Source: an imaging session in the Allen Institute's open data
# A motor cortex neuron that earns water by bursting a quarter of a second after a recurring wave

A mouse was given a water spout that moved whenever one neuron in its motor cortex fired. It collected water on 77% of trials, which looks like voluntary control of a single cell. Yet the cell's timing was tied to something else. About every 1.6 seconds, an abrupt wave of calcium signal appeared at every recorded site in this patch of cortex, during trials, between them and at rest. The neuron that drove the spout burst almost only in the wake of these waves, at a nearly fixed delay of a quarter of a second.

Over half an hour the waves kept their pace, while the neuron doubled the share of them that it answered. This won the mouse no extra water. The waves themselves may not be normal: they resemble the epileptiform discharges reported in related strains of transgenic mice.

## The circuit and the task

The 21 recorded cells lay about 125 micrometres deep in primary motor cortex, in upper layer 2/3, of a seven-month-old female mouse. Excitatory neurons in this layer combine input from the thalamus and other cortical areas, excite one another, and drive the deeper layers that send commands out of the cortex. Here they carried the calcium indicator GCaMP6s, which brightens after firing. A two-photon microscope read them 19 times a second, for nearly four minutes of rest and then 33 minutes of the task. The experimenter chose the cells, so they are not a random sample.

One cell, the conditioned neuron, controlled the spout. After a tone, the mouse had ten seconds to bring the spout six millimetres closer, within reach of its tongue. The further the cell rose above a threshold, set at its median resting brightness, the faster the spout moved. Even with the cell quiet, the spout crept about a third of the way. After each trial came a variable pause, and the next trial could not begin until the cell had stayed below threshold for half a second.

The protocol scheduled blue-light stimulation during that pause, typically for 2.5 seconds, and the mouse had earlier received two brain injections of unrecorded material. Whether light was delivered, or could act on any cells, is unknown. The traces show no clear sign of it.

In other work with this task, mice raised the conditioned neuron's activity within tens of trials, more than that of most neighbours, and their success rate rose with it (Daie and colleagues, 2026 preprint, PMC12991118). This mouse succeeded on nine of its first ten trials. How much practice it had on earlier days is unknown.

Below, a "burst" is a rapid brightening of one cell by at least 100% of its baseline. A "wave" is a rise in the signal shared across the field, measured without the conditioned neuron or the two other most active cells.

## 1. The whole field pulses, with or without a task

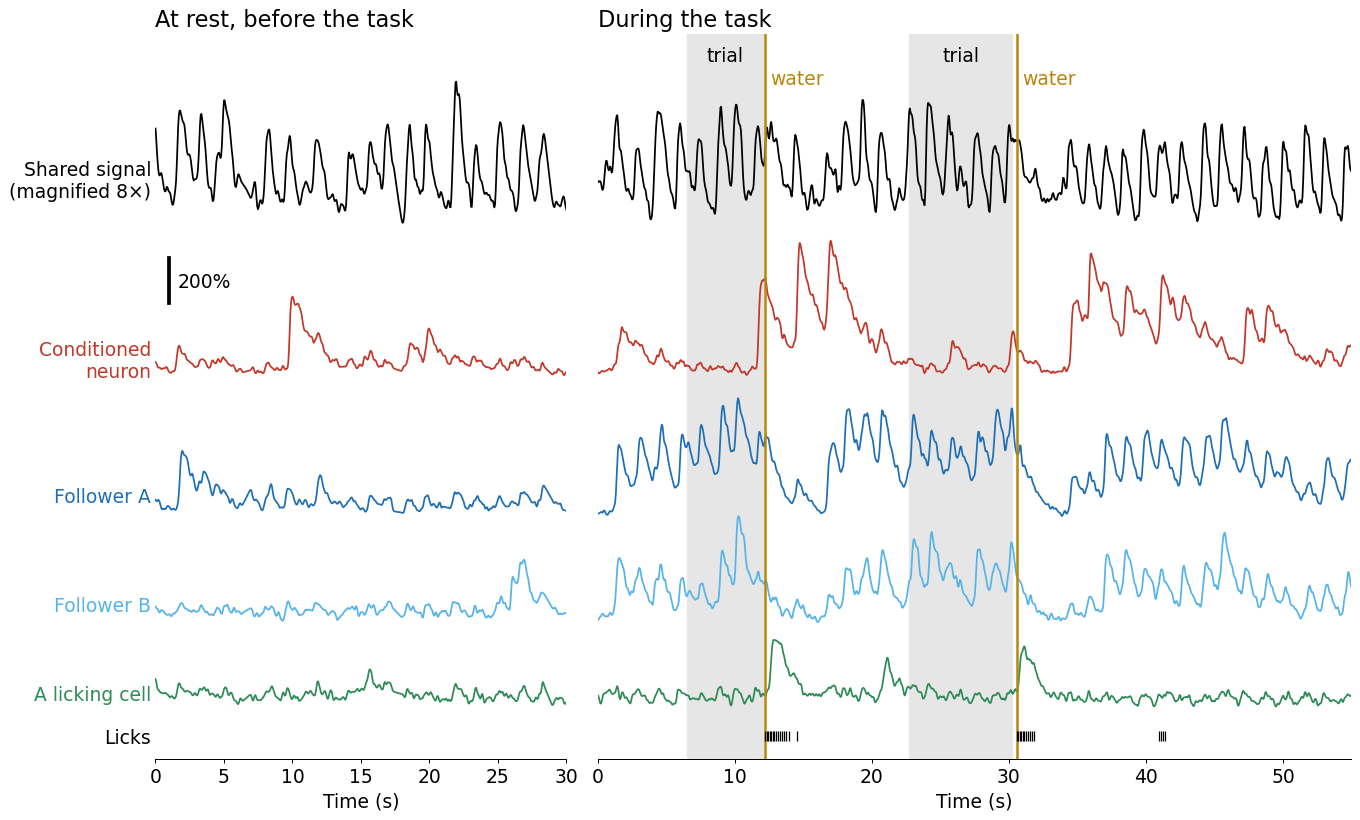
The black trace shows the shared signal, above four individual cells. It pulsed 994 times during the task, or 30 times a minute, and 29 times a minute at rest. A typical wave rose by 36% of baseline in little more than a tenth of a second and lasted about 0.6 seconds at half height. Its size was almost the same at rest, at 35%. Every one of the 21 sites brightened with the wave's first step, by 17 to 47% on average.

The waves were regular without being clocklike. The median interval was 1.65 seconds, half of the intervals lay between 1.4 and 2.1 seconds, and only 2% were shorter than a second. The tissue behaved as if it needed to recover after each event.

Brain movement is a poor explanation. The wave cycle accounted for about 1% or less of the variation in the brain's position, though this was logged only about once a second. Movement should also dim some cells while brightening others. The spout and tone cannot be the source either, because the waves were present before the task began. Much of the shared signal probably comes from neuropil, the mesh of axons and dendrites around the cell bodies. A wave therefore indicates synchronous activity in the tissue, and does not mean that all 21 neurons fired.

Some mice engineered to make GCaMP6 throughout the cortex develop brief, large discharges like those seen between epileptic seizures. These recur at about 0.1 to 0.5 per second, are followed by a refractory period of 0.5 to 1 second, and are strongest in motor, somatosensory and frontal cortex. Behaviour often appears normal (Steinmetz and colleagues, 2017, PMC5604087). That survey found them mainly with a different combination of transgenes, but also occasionally in lines sharing this mouse's indicator gene or its Cre driver.

The waves here, at 0.5 per second, fit that description in shape and spacing. My best guess is that they are such discharges. Without an electrical recording this remains a resemblance. An unusually sharp natural rhythm, or activity tied to a repetitive body movement that barely shifts the brain, is also possible.

## 2. The conditioned neuron bursts at a fixed delay after the wave

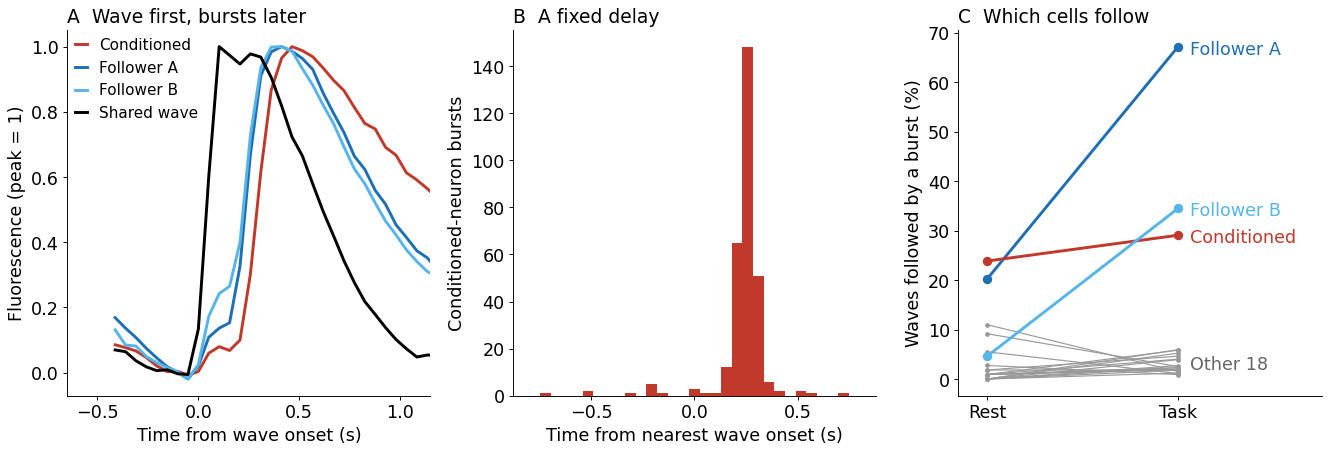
Of the conditioned neuron's 307 bursts during the task, 94% came within half a second after a wave began. Unrelated timing would give 25%, and none of 1,000 time-shifted comparisons exceeded 36%. The median delay was 0.26 seconds, and 86% of all bursts fell within one imaging frame, 0.05 seconds, of that value (panel B). The relationship was already there at rest, when 26 of 33 bursts followed a wave and the median delay was the same.

These bursts were the cell's own signal. They typically rose by 250% of baseline, about seven times the size of the shared wave, and they followed only 29% of waves. The cell's trace shows two separate steps: a small one together with the rest of the field, and then, after a plateau, the large one (panel A). Two other cells, here called followers A and B, did the same slightly earlier, at 0.21 seconds. The shared signal has a slight second hump then too, so other cells probably join in.

These bursts won most of the water. A burst occurred during or just before 78 of the 83 successful trials, against 6 of the 25 misses. On 70 of the successes, at least one such burst was tied to a wave. The spout typically arrived 0.7 seconds after the last burst.

A quarter of a second is far too long for simple transmission across a few local synapses. One plausible mechanism is rebound. A synchronous volley would recruit strong inhibition, and a few excitable cells would fire as the inhibition wore off. A delayed second volley from the thalamus could produce the same timing. Reduced firing after epileptic discharges is known from human hippocampus (PMC3799238), but inhibition was not measured here. In either case, the wave appears to set when the neuron can burst, and something else determines whether it does.

## 3. Different cells follow the waves during the task

From rest to task, the rate and size of the waves were almost unchanged, but the cells that answered them differed (panel C above). Follower A burst after 20% of waves at rest and 67% during the task. Follower B went from 5% to 35%. Both were already more active in the first minute of the task. The conditioned neuron, the only cell that mattered for reward, changed much less overall, from 24% to 29%.

Two other cells moved the opposite way, from about 10% of waves at rest to about 2%. During the task, none of the 18 cells outside the leading trio burst after more than 6% of waves. A field-wide event thus produced large responses in only a few neurons.

The trio did not act as a unit. Followers A and B tended to choose the same waves, with a correlation of 0.45. They are unlikely to be one cell seen twice, since B faded late in the session while A largely persisted. The conditioned neuron's choices were nearly independent of both, with correlations of 0.08 and −0.11. Waves that it answered were no larger than those it skipped.

Engagement in the task may supply a steady excitation to particular cells, bringing them close enough to threshold to answer a wave. Followers A and B might be remnants of a strategy rewarded on earlier days, though this is only a guess. A difference in posture or arousal between rest and task could also select them.

## 4. Drinking interrupts the waves

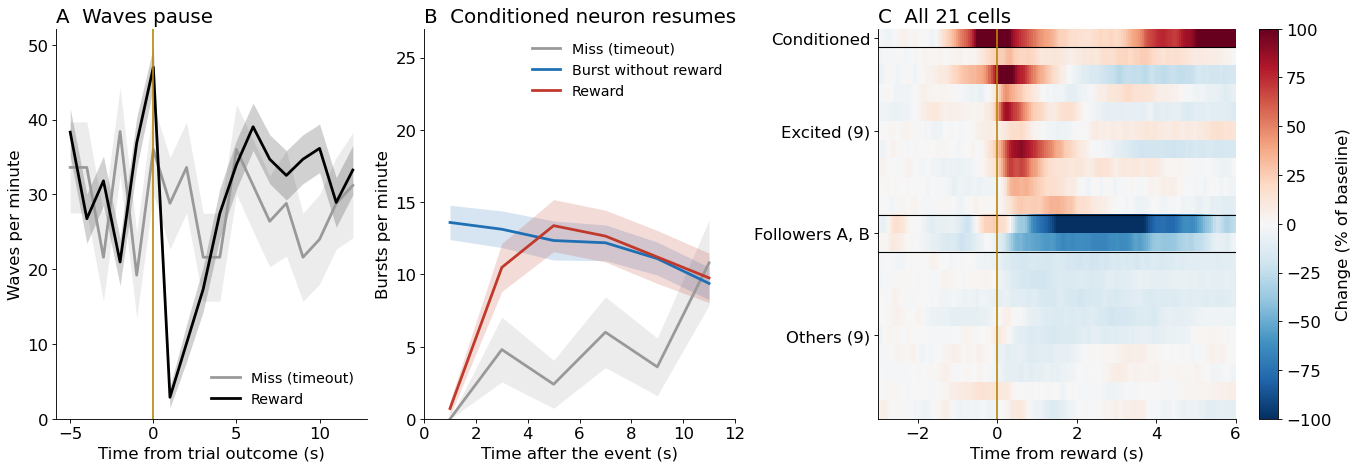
The whole field brightened once as the mouse began to drink, a rise that often counted as a wave. Then, between 0.5 and 3 seconds after water was delivered, the wave rate fell from 29 to 9 per minute (panel A). Leaving out the first half second, the next wave typically came 3.4 seconds after the reward, compared with 1.6 seconds after an arbitrary moment. The pause began before the scheduled light and outlasted the first bout of licking, which ended after about 1.3 seconds.

The end of a failed trial caused no such pause: waves continued at 27 per minute. Nor was the neuron's winning burst responsible, since after bursts far from any reward the next wave arrived on schedule, 1.5 seconds after the previous one. Twelve bouts of licking without water reduced the rate only from 29 to 24 per minute, although these bouts were generally weaker.

Water was not the only thing that could quiet the waves. In one late 44-second stretch, the mouse repeatedly touched the spout and its brain shifted position, perhaps during grooming. Waves fell to about half their rate, the conditioned neuron never burst, and three trials in a row failed. Two shorter episodes of the same kind suppressed the waves at least as much.

Drinking, like other vigorous movement, probably pushes the cortex briefly into a less synchronous state. Acetylcholine is a candidate, because activating its source in the basal forebrain is known to desynchronise cortex (PMC3540901). Sensory and motor input from the mouth could do the same.

When the waves resumed, so did the conditioned neuron (panel B). It burst 13 times a minute from 4 to 8 seconds after reward, against about 4 after a miss. This contrast does not show an effect of water, because the cell fires in clusters and misses select its quiet spells. At the same delay after bursts that won nothing, it burst 12 times a minute.

The earliest returning waves were unusually effective, however. The first drew a burst almost half the time, against 29% for all waves. Allowing for the cell's recent firing and the time in the session, the odds that a wave drew a burst were about 1.8 times higher shortly after reward (95% interval 1.1 to 2.6). Drinking may leave the cell briefly more excitable, although this period also overlapped the scheduled light.

## 5. A different group of cells is active around drinking

Nine of the 20 other cells brightened around the rewarded lick, beyond anything in the shared signal (panel C above). Their average responses ranged from about 20 to 120% of baseline. They reached half their peak in a loose sequence, from 0.3 seconds before the tongue touched the spout to 0.3 seconds afterwards. Six of the nine also responded to licks that produced no water. They are therefore more likely to reflect reaching for and licking the spout than the value of the reward.

Even the most dependable of them gave a clear response on only 61% of rewards. Their preferences nevertheless held. All nine were excited in both halves of the session, and the pattern of responses across all 21 cells correlated at 0.79 between halves, although several cells changed their response size twofold or more. At rest the nine were essentially uncorrelated once the waves were set aside. Common input during drinking probably binds them more than any spontaneous tendency to fire together.

Followers A and B dropped steeply after reward, as expected for cells deprived of their waves. Four or five other cells dimmed by only about 15%, which may be lost neuropil signal. The start of a trial, marked by the tone and the spout's withdrawal, drew small responses of about 7 to 21% from five cells, and no reliable response from the conditioned neuron. Four cells showed no clear response to either trial start or reward, though each produced occasional bursts of its own.

## 6. The conditioned neuron comes to answer twice as many waves

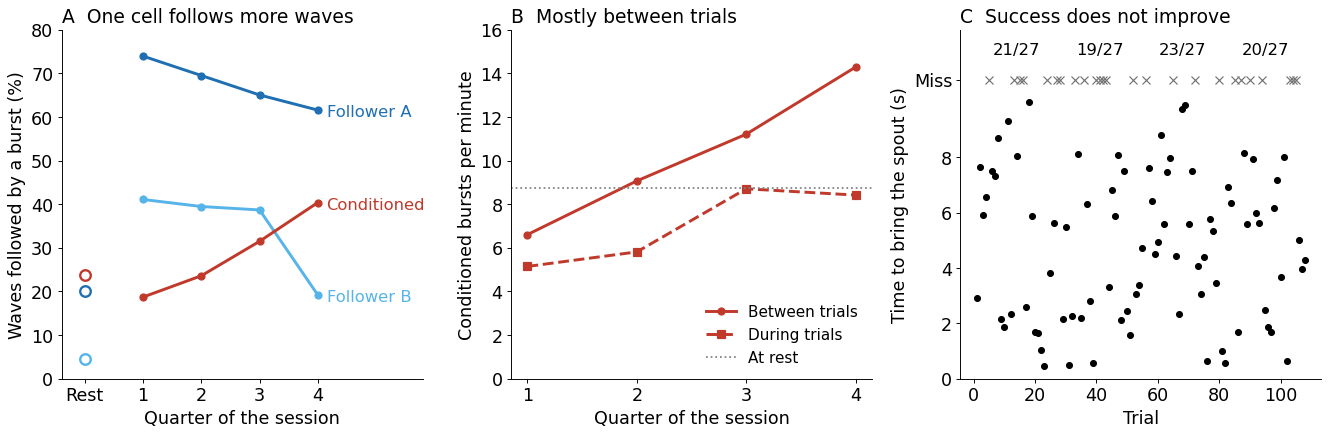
Across the four quarters of the session, the conditioned neuron burst after 19%, 24%, 32% and 40% of waves (panel A). Its burst rate rose from 6.1 to 12.4 per minute, the largest absolute increase among the 21 cells. The waves stayed between 29 and 32 per minute, so the cell gained by taking more of the same opportunities.

A general rise in excitability does not fit. Over the same period follower A fell from 74% of waves to 62%, and follower B from 41% to 19%. The conditioned neuron's baseline brightness did fall by 18%, which could inflate relative changes. However, the doubling remained when bursts were judged by absolute brightness. The additions were small and medium bursts, while the very largest stayed at three to four a minute.

This selective growth resembles the sparse changes reported by Daie and colleagues, who linked them to altered connections within motor cortex. Here, the sequence of wave, burst and water occurred dozens of times, and could have strengthened whichever inputs let this cell answer a wave. One session cannot establish that reward caused the change. The cell began 30% below its resting rate of 8.8 bursts a minute, so part of the rise may be recovery, and one cell with no control over the spout tripled its own rate.

## 7. The extra firing brings no extra water

The mouse succeeded on 21, 19, 23 and 20 of the 27 trials in successive quarters (panel C above). Successful trials took a median of 4.9 seconds, with no trend towards faster completion. Rewards per minute slipped from 2.8 to 2.3.

Most of the firing came when it could not move the spout. Three quarters of the bursts fell between trials, which took up two thirds of the time. Between trials the rate climbed from 6.6 to 14.3 a minute. Within trials it rose from 5.1 to 8.4, about the resting rate (panel B). The rules contribute to this gap, because trials begin only when the cell is quiet and end soon after it bursts. Still, the cell showed no preference for trials even after allowing for its recent firing. Its sinking baseline also worked against the fixed threshold, cancelling some of the gain.

Firing between trials had a cost. Waiting for the cell to fall quiet consumed 27% of the session. The median wait was four seconds after a success and zero after a miss, and the longest was 40 seconds. Daie and colleagues likewise found that greater activity lengthened the gaps between trials.

Resting activity alone would have done about as well as the mouse did. The cell was above threshold half the time, both at rest and in the task. Played through the same trial rules, its resting activity succeeds on 67 to 83% of trials, depending on how the spout is modelled, against the real 77%. That estimate rests on only about 15 trials' worth of rest, but the same calculation gives about 75% for the task activity, close to what happened.

In this one mouse, then, a high success rate required no demonstrable control over when the neuron fired. An ongoing rhythm offered five or six opportunities in each ten-second trial, and one good burst was usually enough. The cell became more likely to take those opportunities, inside and outside trials alike. Whether other mice solve the task this way, and whether the rhythm is a side effect of the indicator used to see it, remain open.

